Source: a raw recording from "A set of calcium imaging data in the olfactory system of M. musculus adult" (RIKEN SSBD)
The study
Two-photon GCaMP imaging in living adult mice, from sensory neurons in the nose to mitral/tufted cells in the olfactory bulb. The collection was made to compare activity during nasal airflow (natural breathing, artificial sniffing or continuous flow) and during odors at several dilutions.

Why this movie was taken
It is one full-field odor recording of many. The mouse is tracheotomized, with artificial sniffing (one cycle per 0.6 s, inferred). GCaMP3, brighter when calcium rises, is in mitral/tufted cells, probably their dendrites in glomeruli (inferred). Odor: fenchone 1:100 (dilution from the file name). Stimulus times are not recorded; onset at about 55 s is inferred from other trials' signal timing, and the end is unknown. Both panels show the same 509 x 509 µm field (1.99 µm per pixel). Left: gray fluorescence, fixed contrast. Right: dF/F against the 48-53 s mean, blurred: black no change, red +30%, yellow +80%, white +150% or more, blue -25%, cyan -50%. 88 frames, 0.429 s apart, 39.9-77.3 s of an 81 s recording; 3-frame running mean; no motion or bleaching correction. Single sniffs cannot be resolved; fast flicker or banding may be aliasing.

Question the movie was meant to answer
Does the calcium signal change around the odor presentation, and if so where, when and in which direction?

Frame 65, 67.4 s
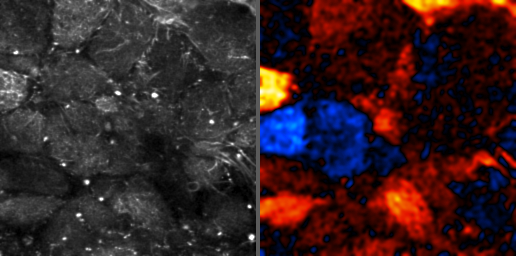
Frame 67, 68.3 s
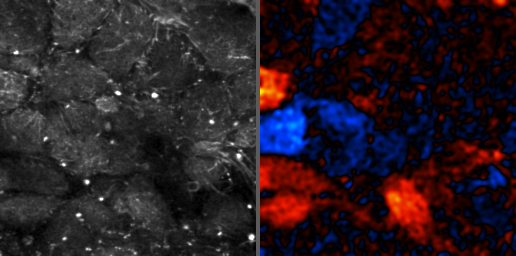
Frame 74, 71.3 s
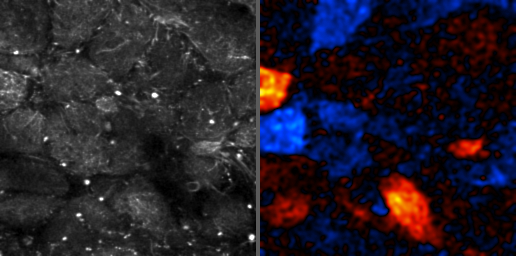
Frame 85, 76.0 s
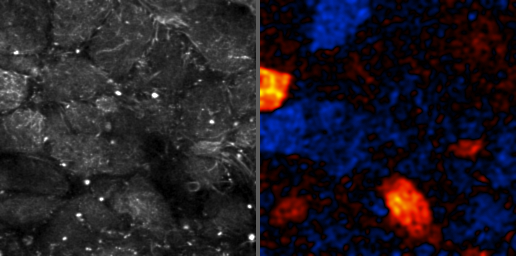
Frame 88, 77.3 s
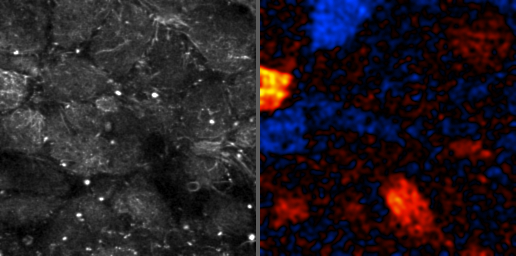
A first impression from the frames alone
Responders split into rebound and undershoot groups after the shared drop. Seen: after about 68.3 s the large lower, strongest edge and compact mid-right units regain calcium and hold it for seconds, while the upper-left and top-margin units go below reference. Size of the odor response does not predict the group: the compact mid-right unit was nearly silent late in the odor, and the top-margin unit was still strongly raised at 67.4 s. Per the notes, the rises recur in two repeats. Inference: each glomerulus may carry its own aftereffect, set by receptor unbinding, adaptation recovery or inhibitory wiring.

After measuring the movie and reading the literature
After-odor glow in some glomeruli, dimming in others
When the smell fenchone appears to stop, three spots in one mouse's olfactory bulb regain activity for seconds while a neighbouring one falls below its starting level; this happens in all three recordings, and the regained activity follows the artificial sniffs about half a cycle out of step with before.

What cannot be tested comes first: there is no odor or breathing trace, no blank, no second concentration and no axon imaging, so odor offset and every mechanism are inferred, from one mouse and one field.

The movie shows dendrites of the bulb's output neurons during fenchone. At about 67-68 s most responders drop together. The reader's three rebounding units all hold, in three of three movies: the lower glomerulus falls to +0.53 and returns to +0.73, the left-edge unit goes from 0.45 to 0.74, and the compact unit rises from +0.07 to +0.35 without a drop of its own. Of the two undershooting units only the upper-left stays low (-0.20); the top-margin unit dips and drifts back. Maps after the odor correlate at 0.94-0.96 between movies, against 0.21-0.29 before it.

The 'two groups' wording goes too far: over half of responding pixels end near reference. Size is not irrelevant either, though its relation is modest and not significant over hand-drawn units.

The useful addition is rhythm. At this frame rate a 0.6 s sniff should appear at 0.66 Hz. Lower and edge have almost no such ripple before the odor and as much after it as during it. So the regained activity is paced by airflow, not purely tonic. Its phase is also reversed: 8 of 8 measurable regions in the rebounding units flip, 0 of 6 elsewhere. These 8 are pieces of three units, one weakly fitted. The lower-left glomerulus is a telling exception: it stays raised but neither rebounds nor flips.

Could processing make this? The three-frame mean shrinks the ripple to about a fifth, but acts equally on all frames and cannot flip selected regions; raster delay is constant; aliasing hides the true delay modulo one cycle. Detrending degree does not matter for the two firm units. Reference choice affects the sign of small undershoots, not the rises.

The cause is open. Residual odor diluted by each clean inhalation is my first choice (about 50%), release from inhibition acting on sniff-gated input my second (35%). 'Each glomerulus carries its own aftereffect' is too wide: it is shown for three rebounding units and one lasting undershoot.

Glomerular OFF and mixed responses are in print; nearest is PMC13066794, where OFF is inverted relative to ON, unlike here. The source paper could not be read. This is a repeatable event of a known kind, with a phase flip worth retesting at faster frame rate with an odor detector in line.

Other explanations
1. Release from odor-driven inhibition, or bulb/cortical afterdischarge (about 35%). For: compact rises as others drop; lower in F1 exceeds its late-odor level; a check favours it. Against: activity is sniff-paced, though sniff-gated input to a disinhibited circuit would look the same. Untested.
2. Per-glomerulus receptor unbinding or adaptation recovery. Unbinding alone predicts monotonic decay, not trough then rise; adaptation recovery needs remaining drive, so it overlaps with the main explanation. Needs axon imaging. About 8%.
3. Second odor delivery or valve artefact after 68 s. Rises are selective and the phase of other regions is unchanged; not excluded without an odor trace. About 5%.
4. Motion, focus, bleaching or display. Drift too small, opposite signs at once, gray panel agrees. About 2%; small focus change not fully excluded.
5. Slow indicator decay. Cannot make a rise after a trough; may explain the lower-left tail.
6. Concentration sensitivity alone sets the sign: the reader's own refutation test. Not runnable with one dilution.

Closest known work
NEAREST: PMC13066794 (opened in passages). Two-photon GCaMP6f of mitral/tufted dendrites, many glomeruli, PID-verified odor; glomerular OFF responses lasting long after odor. Same: compartment, glomerular ON/OFF differences, seconds-long aftereffects. Differs: awake mice, 5 s odors, ON and OFF anticorrelated; here pixel ON-OFF r is +0.67 to +0.73, but only 0.10-0.14 without the two strongest units.
PMC8474650 (opened): 28/500 mitral/tufted glomerular measurements with on and off responses, 2/500 off, 9/500 suppressed; not seen in sensory input.
PMC3578271 (opened in passages): OFF and rebound in juxtaglomerular neurons, offset confirmed by varying duration.
PMC8059884 (opened in passages): glomerulus-specific slow return of glutamate input after offset.
PMC6397952 (opened in passages): cells selective for concentration decreases.
PMC4672005 (opened in passages): lower concentration and adaptation delay responses by milliseconds, far less than 0.3 s.
PMC3761593 (Patterson 2013, 'odor afterimage'; cited): not in the collection, not read.
LEFT AS NEW: only the half-cycle change of sniff phase in rebounding units; no search was aimed at it specifically.

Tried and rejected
- Onset latency as predictor: rho -0.30, p 0.30, after correcting an assumed top-to-bottom raster.
- Baseline brightness: rho -0.02.
- Late-to-peak ratio (adaptation): rho 0.17; 0.38, p 0.19.
- Pre-odor ripple as predictor of undershoot: weak, rho -0.41, p 0.014.
- Clean two-class split: rejected.
- Motion, repeated frames: rejected.
- Sniff frequency: a 0.01 Hz change shifts most phases together by about 35-50 degrees; the relative flip remains.
- Detrending degree 2-5: lower and edge stay within 153-180 degrees; compact 141-178 with poor odor-period fits.
- Other phase changes found: edge also differs by 56-126 degrees between pre-odor and odor, but its pre-odor ripple is near noise; lower-left by 38-50; right-hand dendrites by 10-42 after the odor.
- Literature: all ten searches used; no matches in PMC11908152, PMC4585128; nothing relevant in PMC5951802.

